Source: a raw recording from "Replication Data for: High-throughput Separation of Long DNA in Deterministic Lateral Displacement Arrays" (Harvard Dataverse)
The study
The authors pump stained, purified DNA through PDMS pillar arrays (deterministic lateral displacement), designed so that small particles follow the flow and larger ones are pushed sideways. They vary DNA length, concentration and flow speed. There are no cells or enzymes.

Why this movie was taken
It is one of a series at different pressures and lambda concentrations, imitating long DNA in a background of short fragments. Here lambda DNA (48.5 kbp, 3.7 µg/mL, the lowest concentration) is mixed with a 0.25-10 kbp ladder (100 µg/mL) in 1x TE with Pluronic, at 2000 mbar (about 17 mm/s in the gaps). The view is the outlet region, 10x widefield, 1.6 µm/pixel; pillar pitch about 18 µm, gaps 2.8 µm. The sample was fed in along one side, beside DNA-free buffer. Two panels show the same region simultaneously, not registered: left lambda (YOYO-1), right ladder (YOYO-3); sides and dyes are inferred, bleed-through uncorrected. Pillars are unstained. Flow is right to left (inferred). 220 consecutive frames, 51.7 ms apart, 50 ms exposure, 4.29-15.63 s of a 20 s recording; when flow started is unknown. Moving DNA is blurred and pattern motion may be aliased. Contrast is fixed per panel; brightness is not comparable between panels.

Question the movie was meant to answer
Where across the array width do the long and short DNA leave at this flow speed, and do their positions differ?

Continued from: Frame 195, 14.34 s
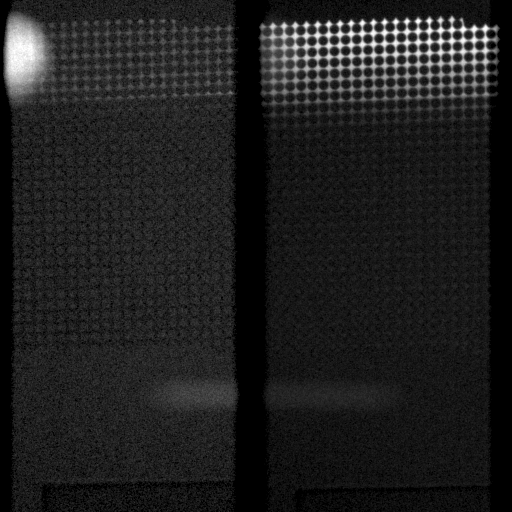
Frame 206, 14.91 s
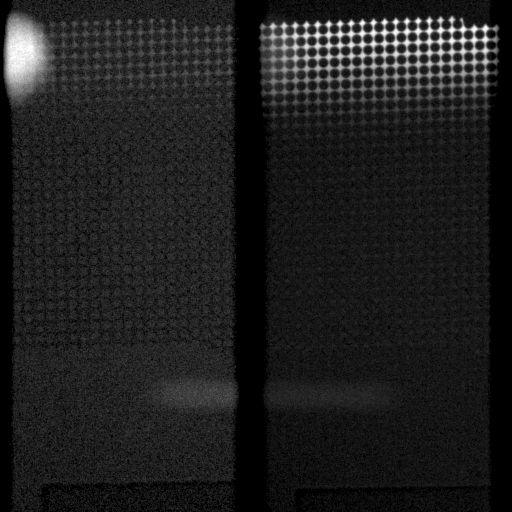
The sharp edge of the DNA stream breaks up and spreads outward into the buffer. Lambda's narrow edge line is still strong at 14.39 s, with the ladder nearly twice its mean in the same row. By 14.49-14.54 s the ladder's outermost rows have about doubled, its widest spread so far, and a trace of lambda appears there too. The ladder's edge then stays broad, easing only slowly to 14.91 s. Its steep edge thus becomes a gradual fade because short DNA moves outward, not because the stream retreats.

Lambda meanwhile loses its edge line. A row about two further in is clearer at 14.44 s, one row in at 14.54 s, a more even spread at 14.65 s, one row in again at 14.80 s, and about two rows in by 14.91 s. Edge enrichment of lambda has thus disappeared as the ladder boundary spread, which ties it to the state of that boundary more than to steady bumping. Unsteady flow, from pressure fluctuations or stretched DNA, remains the likeliest cause, although slight displacement of long DNA that later remixes would look similar.

No clump or lambda lane appears in the buffer.

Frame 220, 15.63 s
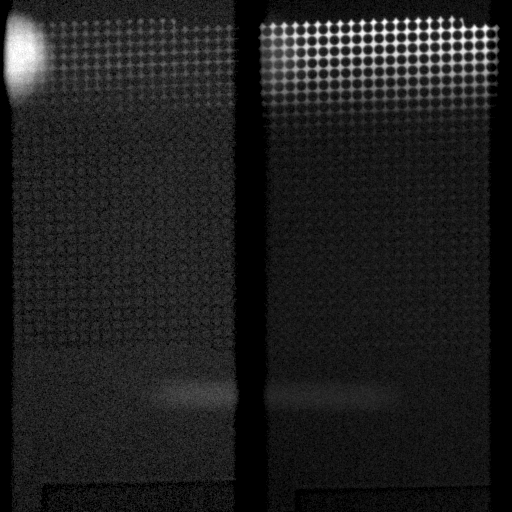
The DNA stream briefly sharpens at the buffer boundary once more, then relaxes. Lambda is strongest in inner rows at 15.16 s, adds a narrow line in its last clear row along the view at 15.27 s, and has lost that line by 15.32-15.37 s. Its maximum lies about two rows in at 15.53 s and inward again at 15.63 s, with faint outer rows upstream. The ladder in the edge row also rises by about a third at 15.27 s, so a shared, unsteady boundary remains likelier than steady bumping of lambda. This cycle took about 0.2 s, like many earlier edge lines, which came at irregular times, so the swings form no rhythm.

To the end, most visible lambda leaves in the ladder's rows beside the wall. Averaged over the recording, however, its centre lies about two thirds of a row (12 µm) outside the ladder's, and in no frame does this reverse. A weak remaining displacement of lambda would do this, although uneven light and uncorrected bleed-through leave the exact profile uncertain. Only rare passages of larger objects or groups of DNA crossed on the bumped side. Shear may deform lambda coils enough to weaken displacement, but one pressure cannot test this.

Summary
A tilted pillar array sorts DNA by effective size: small molecules should zigzag with the flow, while large ones are bumped along the rows. From 4.29 to 15.63 s, ladder DNA leaves in roughly eight or nine rows beside one wall, fading into the buffer. Lambda's weak signal occupies the same rows and never forms a separate lane, but its average centre lies about two thirds of a row (12 µm) further out.

The stream's edge is unsteady. Narrow lines of lambda and ladder light up together in edge rows, for example at 6.05, 6.93, 10.14, 10.50, 11.90 and 14.39 s, usually for 0.1-0.2 s. At 7.60, 11.7 and 14.5 s the ladder instead spreads outward. The timing is irregular.

Rare DNA-rich objects follow rows near the far edge: fast ones at 5.07 and 6.26 s (faint), 7.29 and 12.78 s, and a drawn-out clump creeping through at 2.5-3 mm/s from 8.23 to 8.38 s, preceded by faint DNA from 7.91 s. Sustained bumping fits, but debris is possible.

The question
The movie largely answers it. The ladder leaves beside the wall, and lambda leaves almost entirely within the same rows, with no lane in the buffer. Their positions differ slightly but consistently: lambda's profile falls to half its maximum about two rows further out than the ladder's, and its centre is outside the ladder's in every frame.

Bleed-through is unlikely to produce this. In the companion 10 mbar recording of the same mixture, ladder-filled rows give little or no lambda signal, and leakage within the limit set there would explain only a minor part of the lambda signal here. That recording also shows what full displacement looks like: lambda leaves mostly 14 to 26 rows from the wall, beyond most of the ladder. The loss of separation therefore goes with the higher speed. A sparse displaced fraction could still escape detection, and the far-edge objects do not represent ordinary lambda.

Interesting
1. Lambda and ladder edges fluctuate together, with changes persisting over a few exposures and no clear period. At 10 mbar the ladder's rows vary far less. Elastic waves are known for fast lambda at 400 µg/mL, about four times overlap (PMC10603618, PMC10893274), but lambda here is about a hundredfold more dilute, and pressure may fluctuate. I am confident of the fluctuation, not its cause. Test: logged pressure, then the ladder alone and beads in DNA-free buffer.

2. Speed alone may not abolish displacement. At the same 2000 mbar with 117 µg/mL lambda, lambda fills about 24 rows while the ladder fades over the first dozen, so crowding or entanglement may restore bumping that stretched single coils lose. Confidence is moderate, because the sample streams may have differed in width. Test: lambda concentration series at fixed pressure with a measured inlet width.

3. The 8.23-8.38 s object is about 65 µm long in its core and over 100 µm with its tapered ends, and moves far below the gap speed without visibly fragmenting. It may be a multi-molecule tangle dragging on pillars. I am confident of its slow passage, but only moderately that it is DNA. Test: DNase-treated samples, filtered buffer and buffer-only runs.

